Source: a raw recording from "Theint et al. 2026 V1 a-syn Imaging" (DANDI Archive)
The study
Lewy body dementias involve alpha-synuclein aggregates in cortical neurons and impaired visual perception. The authors inject primary visual cortex (V1) of Thy1-jRGECO1a mice with alpha-synuclein pre-formed fibrils, which seed aggregates, or a control solution, then image the awake mice through a cranial window over the following months to ask how this pathology affects spontaneous and visually evoked activity.

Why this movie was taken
It is one of many recordings in that series, here spontaneous activity in front of a black screen, 2 months after injection, in an awake head-fixed mouse. The file does not say whether fibrils or control were injected. Two-photon imaging of upper-layer V1: jRGECO1a brightens in neurons and their processes when they fire; aggregates are not reported. Left: fluorescence. Right: the same field as rise above each pixel's baseline (30th percentile of this clip), black 0% to white +66%; faint flickering grain is photon noise. Pixels 1.1 µm, each panel about 410 µm wide. Excerpt of raw frames 823-1422 of 3000 (10 Hz), 4 averaged per frame, so 0.4 s per frame, 0 to 59.6 s; brief events are blurred. Frames are aligned and smoothed; motion in depth and bleaching are uncorrected. The clip was not chosen for its content and may be uneventful.

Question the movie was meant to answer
Which neurons in this field are spontaneously active without visual stimulation, how often and how strongly, and is their activity isolated or shared?

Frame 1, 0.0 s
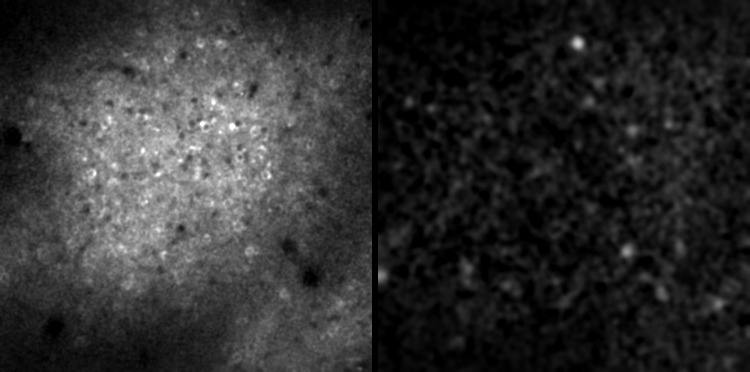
This is a sheet of upper-layer mouse V1, where mostly excitatory pyramidal neurons carry jRGECO1a from the Thy1 promoter. When a neuron fires, voltage-gated channels admit calcium, the indicator binds it and brightens within tens of milliseconds, then fades as calcium is pumped out, losing half its signal in about 0.11-0.18 s in other Thy1-jRGECO1a mice under anaesthesia (PMC6181368). Many somata appear as rings because an export signal keeps the indicator out of the nucleus. The haze between them is neuropil, the packed dendrites and axons through which these cells are connected. Small dark gaps are probably unlabelled cells or capillaries, and the larger voids probably blood vessels.

With only a black screen in view, firing must come mainly from recurrent cortical input, thalamic drive and the animal's arousal or movement. Seeded alpha-synuclein could alter that balance by disturbing synapses or excitability, but this mouse's treatment is unknown and aggregates are invisible here.

At this moment the network is sparsely active. One soma-sized source near the top of the field stands well above its baseline, a second in the lower half is weaker, and a few others barely exceed the noise. The neuropil shows no broad rise, so there is no sign of a population-wide event. A single frame cannot show whether these cells have just fired or are already decaying.

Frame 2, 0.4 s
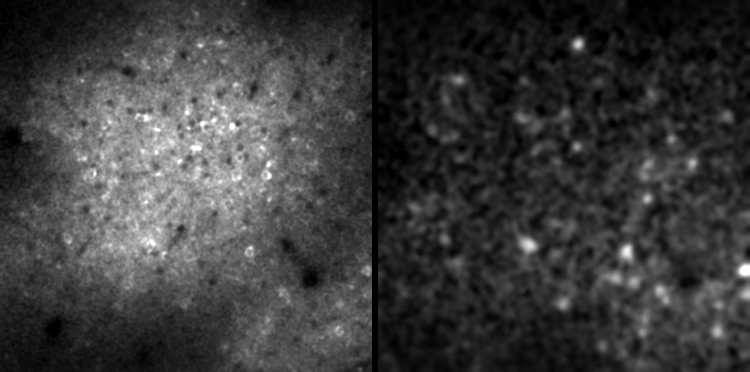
Over 0.4 s the network moves from a few isolated active cells to one of its most widely shared moments: about 15 soma-sized sources now stand clear of their surroundings, against 3 before. The lower-half neuron noted earlier brightens further, so it was still accumulating calcium, probably by firing again or in a short burst. The source near the top stays high, which with so fast an indicator needs continued firing. New soma-sized sources appear in the lower-middle field and, most strongly, at the right edge, with a weaker group around the lower-half cell, while most neurons stay near baseline.

The neuropil between them also rises, by roughly 8% in the upper field and 15% or more toward the lower right. Because it pools many axons and dendrites, this could reflect common input, such as recurrent drive or a change in arousal, reaching many cells but pushing only some to fire strongly. A cell that fires also gains a brighter outline, so newly visible outlines do not by themselves mean the tissue moved. The small dark gaps keep their contrast, so any depth shift was probably small.

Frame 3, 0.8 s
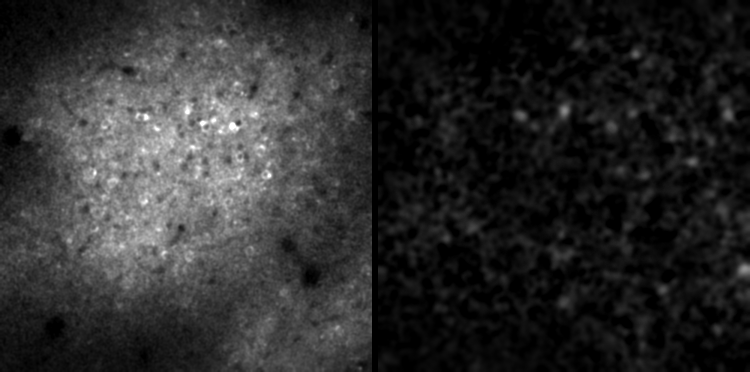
The shared activity ends within 0.4 s: the source near the top, the lower-half neurons and the neuropil fall together, leaving only two sources clear of their surroundings. This is quick, but not too quick for calcium clearance. Thy1-jRGECO1a signals in V1 lose half their height in about 0.11-0.18 s in other work (PMC6181368), so a cell that stopped firing should keep only a tenth to a quarter of its signal here. The lower-half cells keep about a sixth, as the end of a shared burst would leave.

The bright rings fade in raw fluorescence simply because the neurons are dimmer. The small dark gaps hold their contrast. A thin capillary at upper left does look sharper, so a slight depth shift may add to the change but need not explain it.

The right-edge neuron, dimmer by about half and still raised, probably fired a little longer. Two upper-middle somata also stay modestly raised, one slightly brighter, possibly from independent firing.

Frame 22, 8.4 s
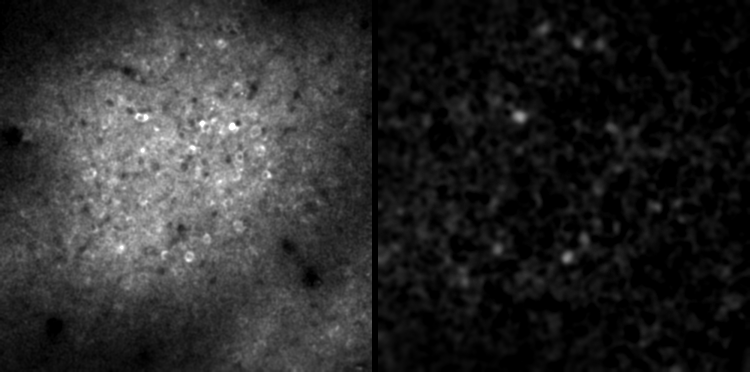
Over these 7.6 s the network fires sparsely, and a changing set of neurons takes turns, usually two to eight clear somata at a time among quiet neighbours, with 14 together at 6.4 s. Some recur. A ringed neuron right of centre in the lower-middle field rises strongly at 2.0-2.4 s, is near baseline by 3.2 s, then rises more weakly at 6.0 s, consistent with separate bursts. The brightest upper-middle soma returns at 2.0-2.4 and 5.2 s, perhaps because it fires often. Other cells give one strong, brief event, such as a lower-left neuron almost alone at 7.6 s.

At 1.6 s the whole field, neuropil and somata, drops about 10% in one step and recovers by 2.0 s; a shallower dip follows at about 7.2 s. Both are nearly uniform and the tissue's fine structure is unchanged. A common loss of input could do this, but so could a brief change in overall brightness.

By 8.4 s the neuropil has partly recovered. One of a touching pair of upper-left somata is clearly active, as it was weakly at 0.8 s, and a lower ringed neuron brightens with a weaker neighbour. Most of this activity looks local rather than population-wide.

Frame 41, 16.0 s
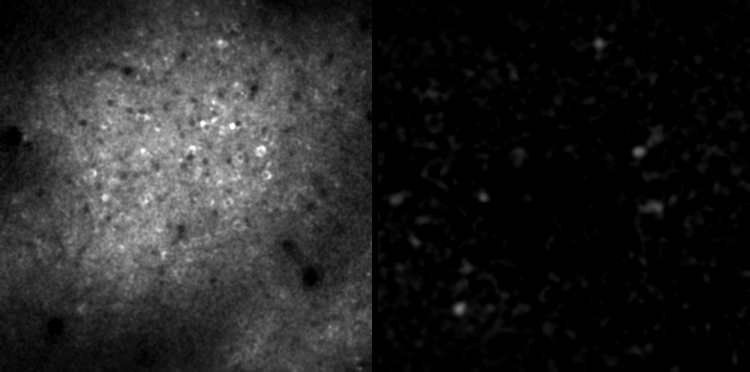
The network stays mostly sparse, then many neurons brighten together from about 14.0 s, peaking at 14.8 s with about 15 active. Before that, single cells dominate: a soma near the top fires strongly at 9.6-10.0 s, little stands out at 10.8 s, and at 13.6 s it returns with one of the touching upper-left pair and the brightest upper-middle soma.

The near-top soma then surges twice, at 14.0-14.4 and 15.2-15.6 s, with two left-edge cells raised alongside it. At 14.8 s two right-of-centre neurons rise most, with weaker somata across the field and a patch of neuropil beyond them toward the right edge. One of the two stays near the top of the range for 1.2 s. An indicator this fast would have faded, so the cell must have kept firing, perhaps under shared recurrent or arousal-related input. The other declines in steps. By 16.0 s both the sustained cell and the near-top soma keep only small residuals, and most of the field is near baseline.

The fine dark gaps in the tissue stay sharp throughout, so depth movement is unlikely to explain the main events.

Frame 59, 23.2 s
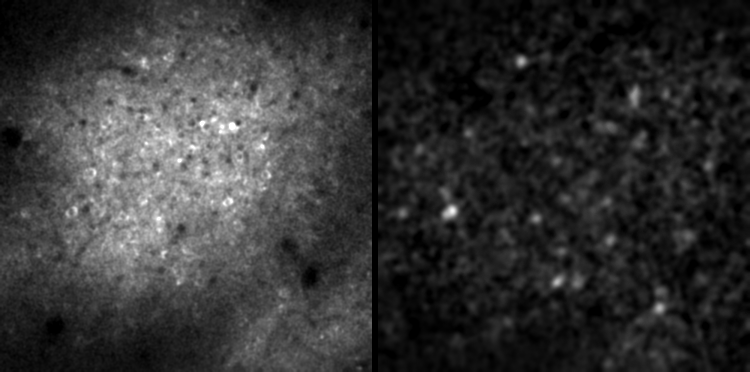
The network again fires mostly one or a few cells at a time, until many sources and the neuropil rise together at 23.2 s. The right-of-centre neuron's residual is largely gone by 17.2 s, supporting the end of a calcium transient. At 18.4 s two widely separated neurons, near the left edge and in the lower-right field, rise strongly over a weak neuropil increase. At 19.2 s one central soma brightens while nearly everything around it is quiet, and it is dimmer but still clear at 19.6 s. This staged decline in an otherwise quiet field is among the clearest evidence so far of isolated firing, probably a short burst. At 20.4 s the near-top soma, an upper-left soma and scattered cells rise together, then fade.

The field dips about 7% at 22.4 s. At 23.2 s it stands about 5% above typical, a ringed neuron on the left rises most, and about seven somata across the field are active. Shared input is plausible. However, a small capillary below the ring loses its dark tail in this same frame, so a slight depth shift may contribute, and neither the ring's rise nor the widespread one is secure evidence of firing.

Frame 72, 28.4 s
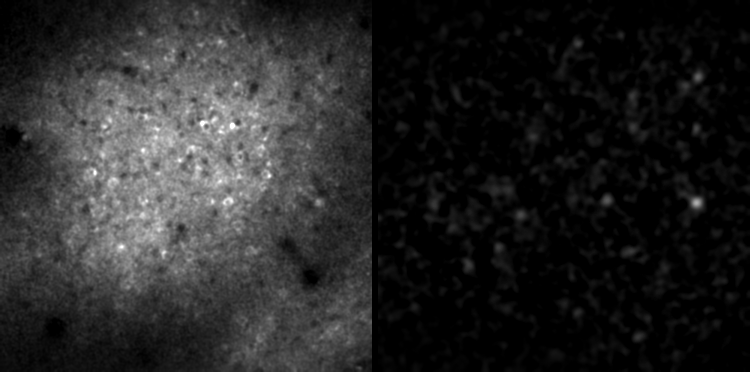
The network quietens, then many neurons brighten together at 26.8 s before activity thins out again. At 23.6 s the field is already back near baseline, with a left-edge neuron and a right-of-centre ring still clear. By 25.6 s only weak sources remain.

At 26.8 s neurons near the top, at upper left and toward the right edge rise most, along with the right-of-centre ringed neuron and patchy central neuropil. Shared recurrent or arousal-related input could recruit such scattered cells. The top and upper-left neurons keep weaker signals at 27.2-27.6 s, as a short burst winding down should. The right-side ring is back to baseline within 0.8 s, which is ample time for this indicator to clear. At 27.2 s the left-edge neuron fires again, later than the main group.

Another right-of-centre neuron peaks at 27.6 s, keeps under half its signal at 28.0 s and is at baseline by 28.4 s, a graded decay that makes its firing credible. Now one right-side soma stands out over quiet neuropil, probably firing locally, while the ringed neuron is only faintly raised.

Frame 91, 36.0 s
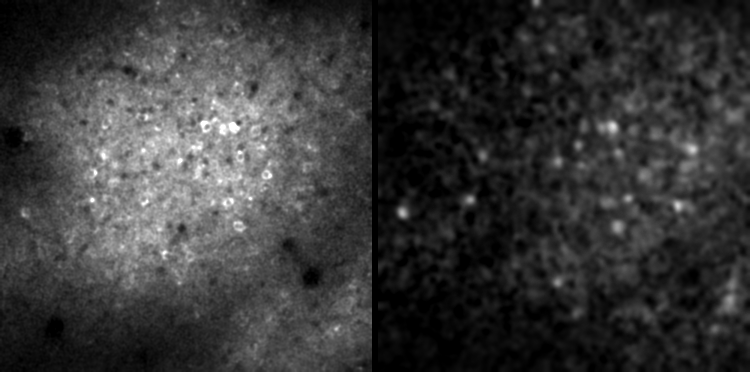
Firing passes between small groups of neurons, then gives way to the broadest shared rise in several seconds. At 30.8 s a handful of lower-field neurons brighten together. The strongest stays high at 31.2 s and falls in steps to a trace at 32.0 s, as a burst that winds down would.

At 32.0 s two neighbouring right-of-centre neurons rise strongly over a much weaker background, probably in bursts. The upper one is the brightest upper-middle soma, the right-hand member of a close upper pair. It falls to about a quarter within 0.4 s and is near baseline by 33.6 s, when almost the whole field is quiet. It rises weakly at 34.8 s and strongly at 35.2 and 36.0 s, so repeated firing is credible.

At 34.0 s a left-side neuron fires almost alone, to the top of the measurable range. It keeps under half of that 0.4 s later, among the clearest isolated events of the clip. A right-side neuron then climbs over 34.4-35.2 s. At 36.0 s the neuropil rises about 11% across the right half but 4% on the left, with about 11 somata. The small dark gaps and quiet cells stay sharp while rings brighten in place. This favours recurrent or long-range input reaching one part of the field over movement.

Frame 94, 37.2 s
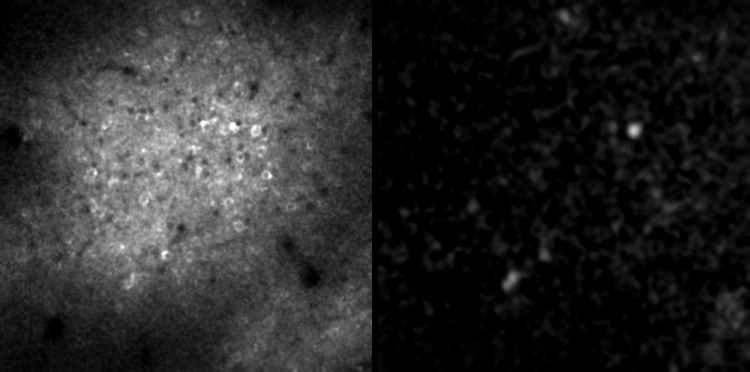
The shared rise fades, and by 37.2 s one neuron stands out over a nearly silent field. The neuropil falls unevenly over about 1.2 s: the left half is near baseline by 36.4 s while the right stays about 5% raised until 36.8 s. With an indicator that halves in under 0.2 s, this lingering implies that input to the right side tapered off rather than stopping at once, which makes real shared activity at 36.0 s more plausible.

A lower ringed neuron climbs to a peak at 36.4 s and is near baseline 0.4 s later. A far-left ring, raised at 36.0 and 36.4 s, is lost over the same step. Both losses are close to what calcium clearance allows once firing stops.

The neuron just right of the close upper pair rises at 36.4 s, weakens at 36.8 s and returns more strongly at 37.2 s. Its outline dims and brightens in place while the neighbouring ringed cell and dark capillary stay sharp, which fits two bursts better than a change of focus. A lower-field neuron also rises modestly, probably from local firing.

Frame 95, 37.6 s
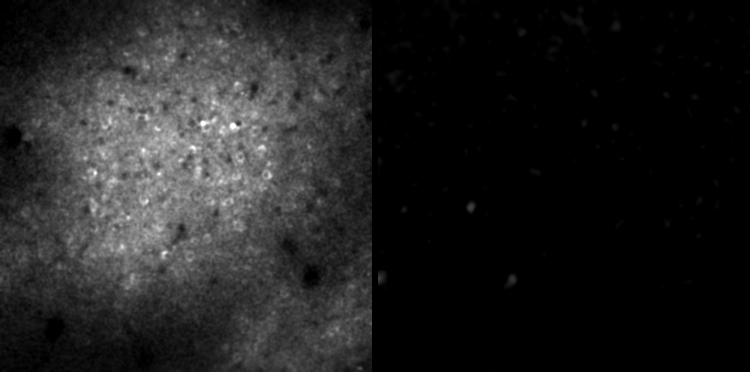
The whole field drops below its quiet level within 0.4 s, by about 5% in the upper field and 10% or more at its lower margin. The baseline already represents relatively quiet moments, so stopping spikes leaves little room for so sudden a further drop. Neuropil and somata drop together, and even the noise grain nearly vanishes. Yet the tissue has not visibly moved: rings, capillaries and small dark gaps hold their places and sharpness. A brief change in overall brightness is therefore likely. A shared fall in neuropil calcium could contribute, but nothing here separates the two.

The neuron just right of the close upper pair loses its strong rise, but its ring stays faintly visible in the same place beside unchanged neighbours. It has probably stopped firing and cleared its calcium, with the field-wide drop hiding any remainder.

The lower-field neuron stays weakly raised while its surroundings fall, as decaying calcium could explain. A left-side source also stays modestly raised, possibly from local firing, but too weakly to be sure.

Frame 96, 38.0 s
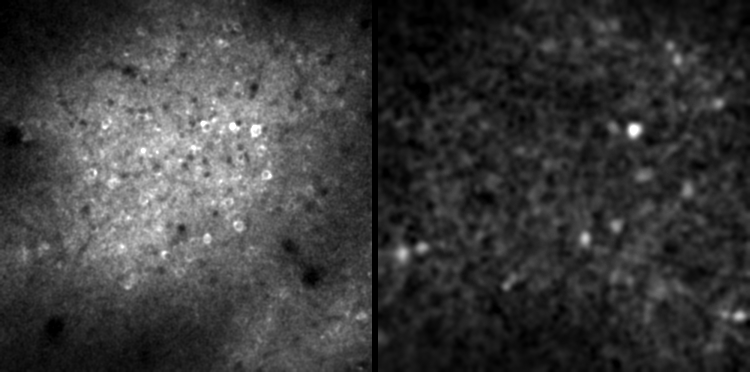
The field jumps from its dip to about 9% above its typical level within 0.4 s, one of the strongest rises of the clip so far, with about ten somata active. This is more than a return to baseline. Neuropil and somata rise everywhere, somewhat more to the right and below. Such evenness does not exclude real activity: in mouse V1, stimulus-independent neuropil fluctuations stay coherent over at least 200 µm (PMC5519560). Common recurrent or arousal-related input could therefore produce it, although recovery of overall brightness after the dip may add to the size of the step. The tissue's fine structure is unchanged, so movement is not needed.

The neuron just right of the close upper pair reaches the top of the measurable range, brighter than before the dip, in the same ring beside unchanged neighbours. A fresh burst is the simplest reading. Two ringed neurons in the lower field also rise again.

The left-side source raised at 37.6 s is near baseline. Sources at the far left and lower right edge could be local firing, joined to the shared rise, but one frame cannot confirm it.

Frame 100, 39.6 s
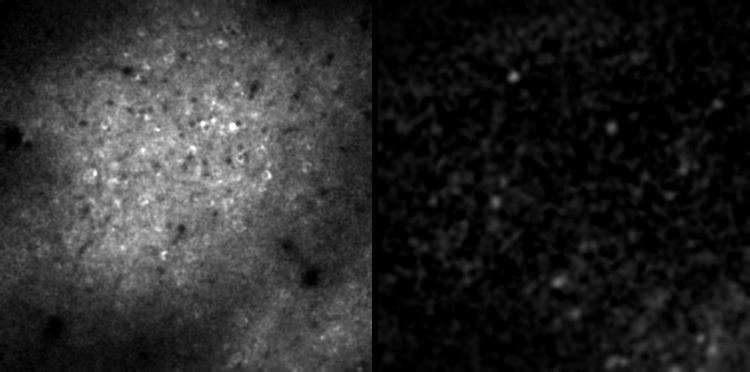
The shared rise persists through 38.8 s, making it the strongest and most sustained of the clip so far, then the network settles toward quiet. The field stands about 9-11% above typical for three successive frames, 1.2 s, with 10-11 somata active. It halves by 39.2 s and is near baseline by 39.6 s, a graded end that suggests shared input stopping and calcium clearing. The neuropil stays raised longest toward the lower right.

On top of it, neurons take turns. A soma left of centre rises abruptly at 38.4 s, stays high at 38.8 s, is weaker at 39.2 s and near baseline by 39.6 s. It can be found in raw fluorescence throughout, so it probably fired a short burst. Several lower-right neurons rise at 38.4 s. A neuron low in the field peaks at 38.8 s and fades in steps, and a right-side neuron peaks in the same frame. Such offsets suggest that common drive recruits cells individually.

The neuron just right of the close upper pair drops by more than half by 38.4 s and keeps fading, as the end of a burst should; its ring remains faintly in place. The pair's right-hand member stays modestly raised even in the quiet field, perhaps from continued firing.

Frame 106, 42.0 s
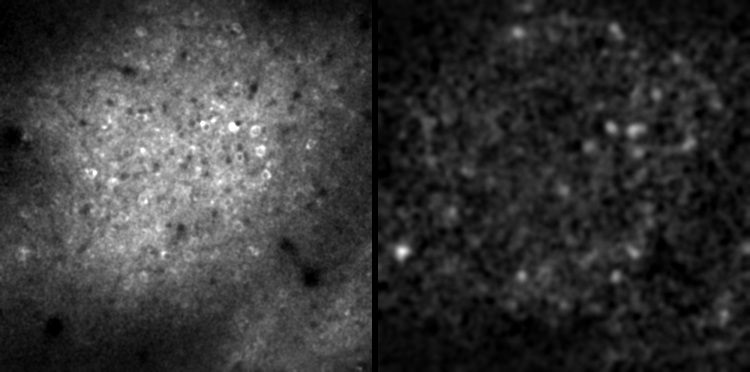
The network fires in a brief cluster, goes quiet for about a second, then brightens broadly again. At 40.0 s the right-hand member of the close upper pair and a right-side neuron rise to the top of the measurable range over raised neuropil. Both keep somewhat under half their signal at 40.4 s, so these were probably short bursts, helped by shared input. At 40.4 s the left-of-centre neuron that fired at 38.4 s rises strongly again, with a neuron at the left edge still raised at 40.8 s. Such staggered timing suggests cells recruited individually.

The neuropil falls in steps to below baseline by 41.2 s while the upper pair stays in view, so falling common input is plausible. The left-of-centre cell is at baseline within 0.4 s, quick but possible for an indicator that halves in under 0.2 s.

At 42.0 s neuropil and about nine somata rise together, nearly evenly across the field. The pair's right-hand member rises again, probably refiring, and the ring beside it brightens in place while the dark gaps around it stay unchanged. This favours shared activity over a change of focus. A second left-edge neuron, below the first, rises most.

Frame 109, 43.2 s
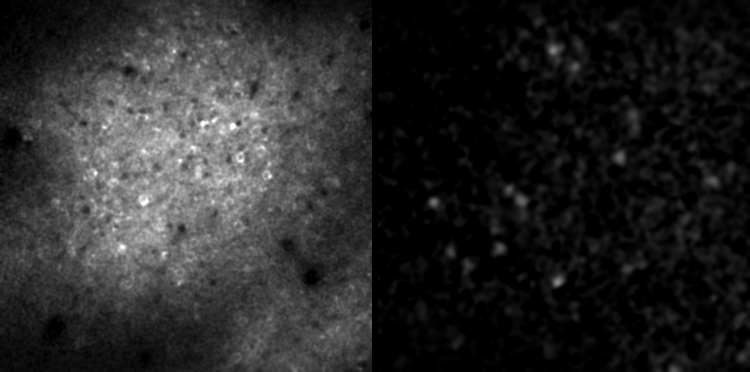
The shared rise ebbs over about 1.2 s while individual neurons take turns. The right-hand member of the close upper pair gives good evidence of firing: its signal weakens in steps from 42.0 s to near baseline at 43.2 s, while the soma stays visible in raw fluorescence. Since jRGECO1a halves in under 0.2 s, so slow a fall suggests a burst that tapered off rather than one that simply stopped.

The lower of the two left-edge neurons, strongest at 42.0 s, keeps about a third of its rise at 42.4 s and then nothing, as calcium clearing after firing would look. Two right-of-centre neurons peak at 42.4 s. The upper one keeps a trace at 42.8 s, so a brief burst is credible. Its ring looks filled at the peak, perhaps only because the bright cytoplasm spills over a small nucleus at this resolution.

By 43.2 s the left neuropil is near or below baseline while the right stays slightly raised, perhaps from uneven input. Somata left of centre and below the pair rise modestly, probably from local firing.

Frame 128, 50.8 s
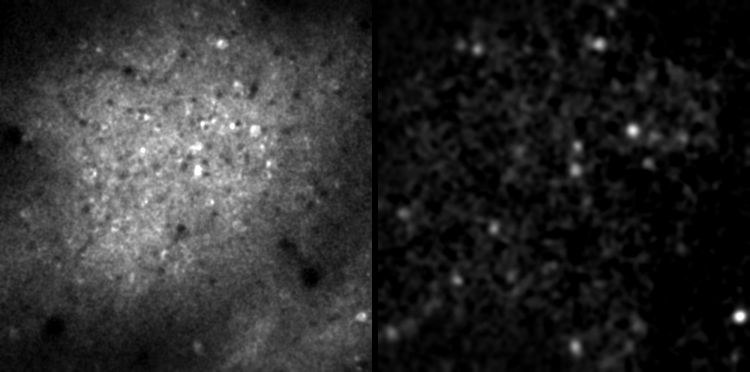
The network drops into a lull, then activity moves from the left edge to the upper pair, then to the lower-right field, before scattering again. At 44.4 s the whole field falls near or below baseline while the upper pair and many rings stay in view, so less shared input is plausible, though a small brightness change remains possible. At 45.6-46.4 s the left-edge neuron fires for over a second.

At 47.2 s the pair's right-hand member and a neighbour rise strongly over raised neuropil, probably in bursts, and both have largely subsided by 47.6 s. From 48.4 s the neuropil brightens, about 5% over most of the field but nearly 20% in a band along its lower edge. One lower-right neuron stays at or near the top of the range from 48.4 to 50.0 s, so it must keep firing. Two others join it at 49.2-49.6 s, suggesting local recruitment through shared or recurrent input. All three have faded by 50.8 s.

A lower-right edge neuron appears, fades and returns, probably refiring. From about 48.4 s the tissue's small dark gaps lose contrast and its fine pattern departs from before, so here movement in depth does contribute, and the lower-edge band and the scattered top and central somata at 50.8 s are less secure.

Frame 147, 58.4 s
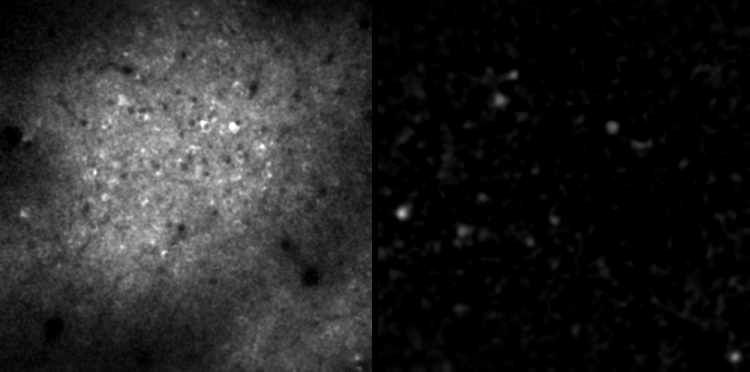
The network's activity moves among small groups of neurons, with another broad rise at 54.8 s, then subsides to a quiet state. The central and lower-right-edge neurons raised at 50.8 s strengthen at 51.2 s. The edge neuron holds a high signal until 52.0 s, so it probably kept firing, while the lower central soma fades in steps.

A neuron beside the lower-right vessel is raised from 51.6 s and peaks at 53.2 s, when left-side and right-edge neurons are also strong. The latter two are weaker at 54.4 s, consistent with bursts winding down. At 54.8 s neuropil and about ten somata rise across the field, but the small dark gaps blur more than at any other moment, so this shared rise is largely confounded by movement. A lower-central pair dominates at 56.0 s.

At 56.8 s a right-side neuron fires to the top of the range and is still strong at 57.2 s as the right-half neuropil rises modestly, perhaps through shared input. By 58.4 s this is gone, while a left-edge neuron, bright since 57.2 s, stays raised. Over 1.2 s this outlasts the indicator's decay, so it probably kept firing. A crescent below the close upper pair may be a cell only partly in the plane.

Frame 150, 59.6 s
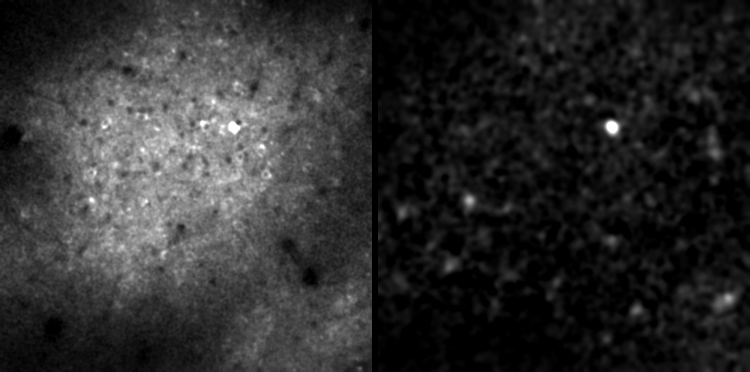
One neuron fires strongly while the network around it stays weakly active. The right-hand member of the close upper pair is modestly raised at 58.4 s, holds at about the same level at 58.8 s, then climbs through 59.2 s to one of the strongest signals in the clip at 59.6 s, the top of the measurable range. This stepwise rise fits a burst in which calcium enters faster than the cell clears it. The soma stays visible in raw fluorescence throughout and its partner does not brighten with it, so focus alone is an unlikely cause. It rises clearly about a dozen times in the clip, yet stays silent for long stretches, such as 15-23 s and 48-57 s, so its firing comes in episodes.

The neuropil recovers only faintly, so any shared input is weak. A lower-right neuron strengthens over the last 0.8 s, and a left-side soma brightens in the final frame beside an unchanged dark gap, both perhaps from local firing.

The left-edge neuron is near baseline by 58.8 s, a fall that calcium clearance can explain once firing stops, and is faintly raised again at the end.

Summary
Neurons in upper-layer V1 fire when recurrent, thalamic and arousal-related input drives them past threshold. Calcium then enters and brightens jRGECO1a, and the signal fades as calcium is cleared, within 0.11-0.18 s to half in other Thy1-jRGECO1a mice under anaesthesia (PMC6181368). With only a black screen in view, this network was mostly sparse, with a median of four clear somata at once. A left-side neuron fired almost alone at 34.0 s, a central one at 19.2-19.6 s. Broader rises of somata and neuropil came at about 0.4, 6.4, 14.8, 23.2, 26.8, 36.0, 40.0 and 42.0 s, and most strongly at 38.0-38.8 s, when the field stood 9-11% above typical for 1.2 s. At 36.0 s the rise was mainly on the right. One-frame field-wide drops at 1.6 and 37.6 s left the tissue's structure unchanged, so they were not visibly displacement; their cause is open. Structure did change at about 48-55 s, so movement in depth clouds that stretch.

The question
The movie answers this largely, within limits. About 130 soma-sized sources rose at least 25 percentage points above their surroundings at some point, 59 of them only once and about 40 three times or more, though about a tenth of randomly placed spots also pass that mark. The most active were a soma near the top (6.4, 9.6, 14.0-15.6 s), the right-hand member of the upper pair (2.4, 5.2, 32.0, 35.2-36.0, 40.0, 42.0, 47.2, 59.6 s) and a left-edge neuron. An upper-left soma beside a vessel rose as often, but movement could mimic that. The strongest events reached the +66% display limit, so their true size is unknown. Isolated activity is well supported (19.2, 34.0 s). Shared activity is too: cells coincided more, and fell silent together more, than when their timings were shuffled, even leaving out 48-55 s. Neuropil light spilling into somata could add some of this. Spike rates cannot be given, and with treatment unknown, nothing here bears on alpha-synuclein.

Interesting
1. The upper pair's right-hand member looks bright and filled even when silent (16.0 s), while many neighbours are rings. It may have high resting calcium, be cut away from its nucleus, or hold indicator in lysosomes, as reported for jRGECO1a (PMC4846379); nuclear filling was not seen in these lines (PMC6181368). I am confident of the appearance, not the cause. A z-stack with a nuclear marker would help.

2. Near-uniform drops lasting one frame (1.6, 37.6 s) take the field 8-10% below typical, and similar ones occur in another recording of this mouse. They could be brightness changes or a pause in shared neuropil activity. I am sure of the drops, unsure of the cause. Recording laser power, running and pupil size with a calcium-insensitive fluorophore would separate these.

3. Neuropil changes unevenly, rising about 11% on the right against 4% on the left at 36.0 s and staying higher there at 36.4 s. With fine structure unchanged, local axonal input is more likely than tissue tilt. Moderate confidence. Imaging with axonal labelling would test it.

